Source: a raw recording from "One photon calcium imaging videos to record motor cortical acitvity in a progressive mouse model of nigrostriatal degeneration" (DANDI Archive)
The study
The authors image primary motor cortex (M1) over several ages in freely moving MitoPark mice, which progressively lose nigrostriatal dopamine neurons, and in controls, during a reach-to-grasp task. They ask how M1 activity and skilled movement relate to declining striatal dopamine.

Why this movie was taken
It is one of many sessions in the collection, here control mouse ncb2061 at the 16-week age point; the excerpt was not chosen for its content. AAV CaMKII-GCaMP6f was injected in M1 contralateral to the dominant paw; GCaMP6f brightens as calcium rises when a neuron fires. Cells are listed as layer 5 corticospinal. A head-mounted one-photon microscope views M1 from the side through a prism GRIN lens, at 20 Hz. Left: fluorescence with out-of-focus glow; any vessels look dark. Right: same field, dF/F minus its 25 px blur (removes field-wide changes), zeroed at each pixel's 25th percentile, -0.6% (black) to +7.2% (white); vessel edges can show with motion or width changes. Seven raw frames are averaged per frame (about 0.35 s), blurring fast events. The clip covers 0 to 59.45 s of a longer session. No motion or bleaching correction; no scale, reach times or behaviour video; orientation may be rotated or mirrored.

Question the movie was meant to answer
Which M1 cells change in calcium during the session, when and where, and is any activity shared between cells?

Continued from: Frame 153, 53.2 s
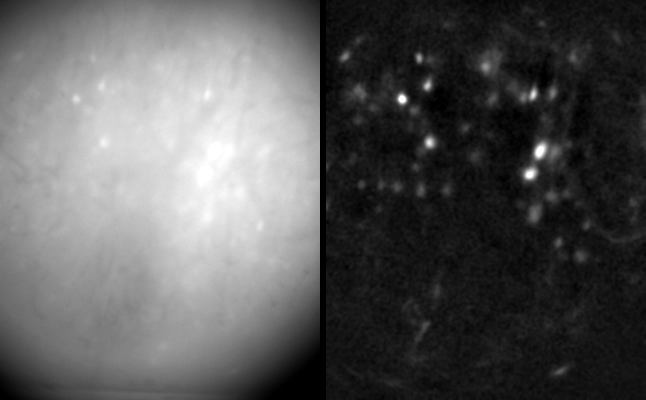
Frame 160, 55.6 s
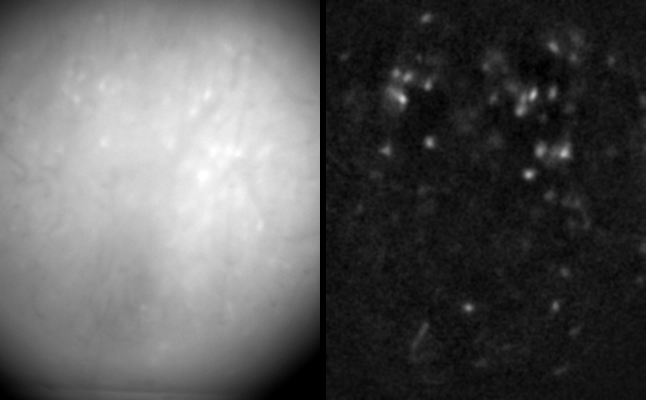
The strong M1 ensemble on the opposite flank tapers, and firing passes to close neighbours. Its brightest pair holds to about 53.5 s. The upper cell then weakens sooner and the lower one follows, both fading over about 2 s, so firing probably falls gradually rather than stopping at once. As they fade, a soft signal beside the upper cell persists, and a cell just beyond it builds from 54.6 to 55.3 s and stays active. The row of three no longer acts together: two members strengthen again to a peak near 54.2 s, while the third nearly vanishes by 54.6 s and returns by 55.3 s. A new cell appears below the row from 54.9 s.

On the earlier flank, one neighbour switches on by 53.9 s and another by 55.3 s as the bright cell declines. Such local turnover on both flanks fits shared excitation with individually timed firing, though overlapping light may mix neighbours.

A compact deep cell is active by 54.6 s and another by 55.3 s. Rippling at 54.6 s signals motion, but both outlast it, favouring calcium. The weak flank row fades piecemeal, and the curved line below the group is gone by 53.9 s, without any soma appearing to claim it.

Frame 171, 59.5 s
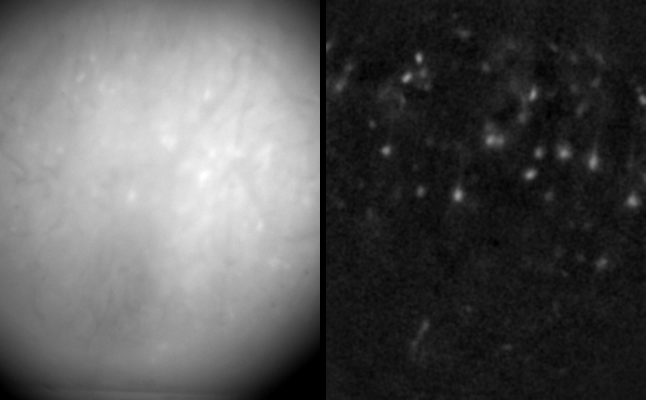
M1 passes through a short lull, then re-fires much of an earlier ensemble on both flanks before handing over to a different set. Most active cells dim together until 57.0 s, so common drive probably drops. A cell below the opposite-flank group recovers by 57.4 s as a mid-field cell appears. By 58.1 s both are strong, and two compact cells in the four-cell flank group have brightened sharply, clearly in raw fluorescence too. At least six of these cells, spread over both flanks, were also active together near 36.4 to 36.8 s, and the two patterns match far better than expected from cells firing independently. The return of one distributed group after about 21 s is the clip's strongest sign of shared activity.

A streak at the field edge and the deep vessel line change as well, but the tissue barely shifts sideways, so motion explains little; a small repeated focus change cannot be excluded.

By 59.5 s the flank pair weakens while three separated somata appear with parallel processes, strong support for aligned apical dendrites. The clip thus ends as it ran: partly shared recruitment, individually timed firing, and no behavioural record to explain its triggers.

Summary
Excitatory M1 neurons combine cortical and thalamic input along apical dendrites and send motor commands onward. GCaMP6f reports their firing as slow calcium rises. Activity here stayed sparse and kept changing membership. Separated cells rose together at 1.7 to 2.8 s, kept recruiting to about 4 s, then dropped out individually. Further partly shared recruitments came at 9.8 to 10.5 s, 14.0 to 14.7 s and 18.9 to 19.6 s. Activity peaked near 24 to 26 s, with a deep trio prominent; two of its cells then tapered while the third fired again. A lull near 35 s gave way to cells on opposite flanks by 36.4 s, and four flank neighbours fired nearly together at 40.2 s. A broad ensemble built from 43.4 s to a second peak near 46.2 s, when one flank neuron showed calcium in both soma and dendrite. The opposite flank led at 51.8 to 53.5 s. After a lull at 57.0 s, at least six cells that had fired together near 36.4 to 36.8 s fired together again at 58.1 s. Probably, common input opens these episodes, while each cell's own inputs and recurrent excitation set its duration.

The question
The movie answers this partly. Which cells change, where and when is fairly clear for the stronger cells: the column cell at 15.0 s, the deep trio at 26.2 s, the flank cells at 45.5 s and the process-bearing somata at 59.5 s. Most stand out in raw fluorescence. Some sharing is supported. Over the clip, onsets cluster somewhat more than when each cell's timing is shuffled, though most single episodes stay within chance. The return of the 36.4 to 36.8 s pattern at 58.1 s is far beyond chance. Sideways tissue shifts do not track recruitment overall, although those at 18.9, 46.5 and 51.1 s coincide with it; focus changes were not measured, and overlapping light can mix neighbours. Any rise common to the whole field was filtered out. Without reach times, no episode can be tied to movement, and one control session cannot address dopamine loss.

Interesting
1. Active somata occupy much of the depth along the dendrite axis, with a deep trio at 26.2 s and many cells nearer the end where processes point. The CaMKII promoter is not specific to corticospinal cells, so several layers or excitatory types may be included. I am moderately confident of the spread, but not of layer identity without a scale. Histology and retrograde labelling from spinal cord would test it.

2. A group spanning both flanks fired near 36.4 to 36.8 s and again near 58.1 s, and two of its cells also led at 53.2 s. It could be an ensemble tied to one movement or movement phase, a recurrently connected group, or cells exposed by the same small focus shift. I am confident that the pattern returned, but not why. Reach times, many more repeats and a calcium-independent fluorophore would separate these.

3. Neighbours that overlap in activity often diverge, as in the flank pair at 47.6 to 51.4 s, where both sagged but only one fired again. This could reflect individually weighted input, recurrent excitation or intrinsic persistence. I am fairly confident of the divergence, but not the mechanism. Demixed traces across many reaches, then two-photon imaging with targeted stimulation, would test it.

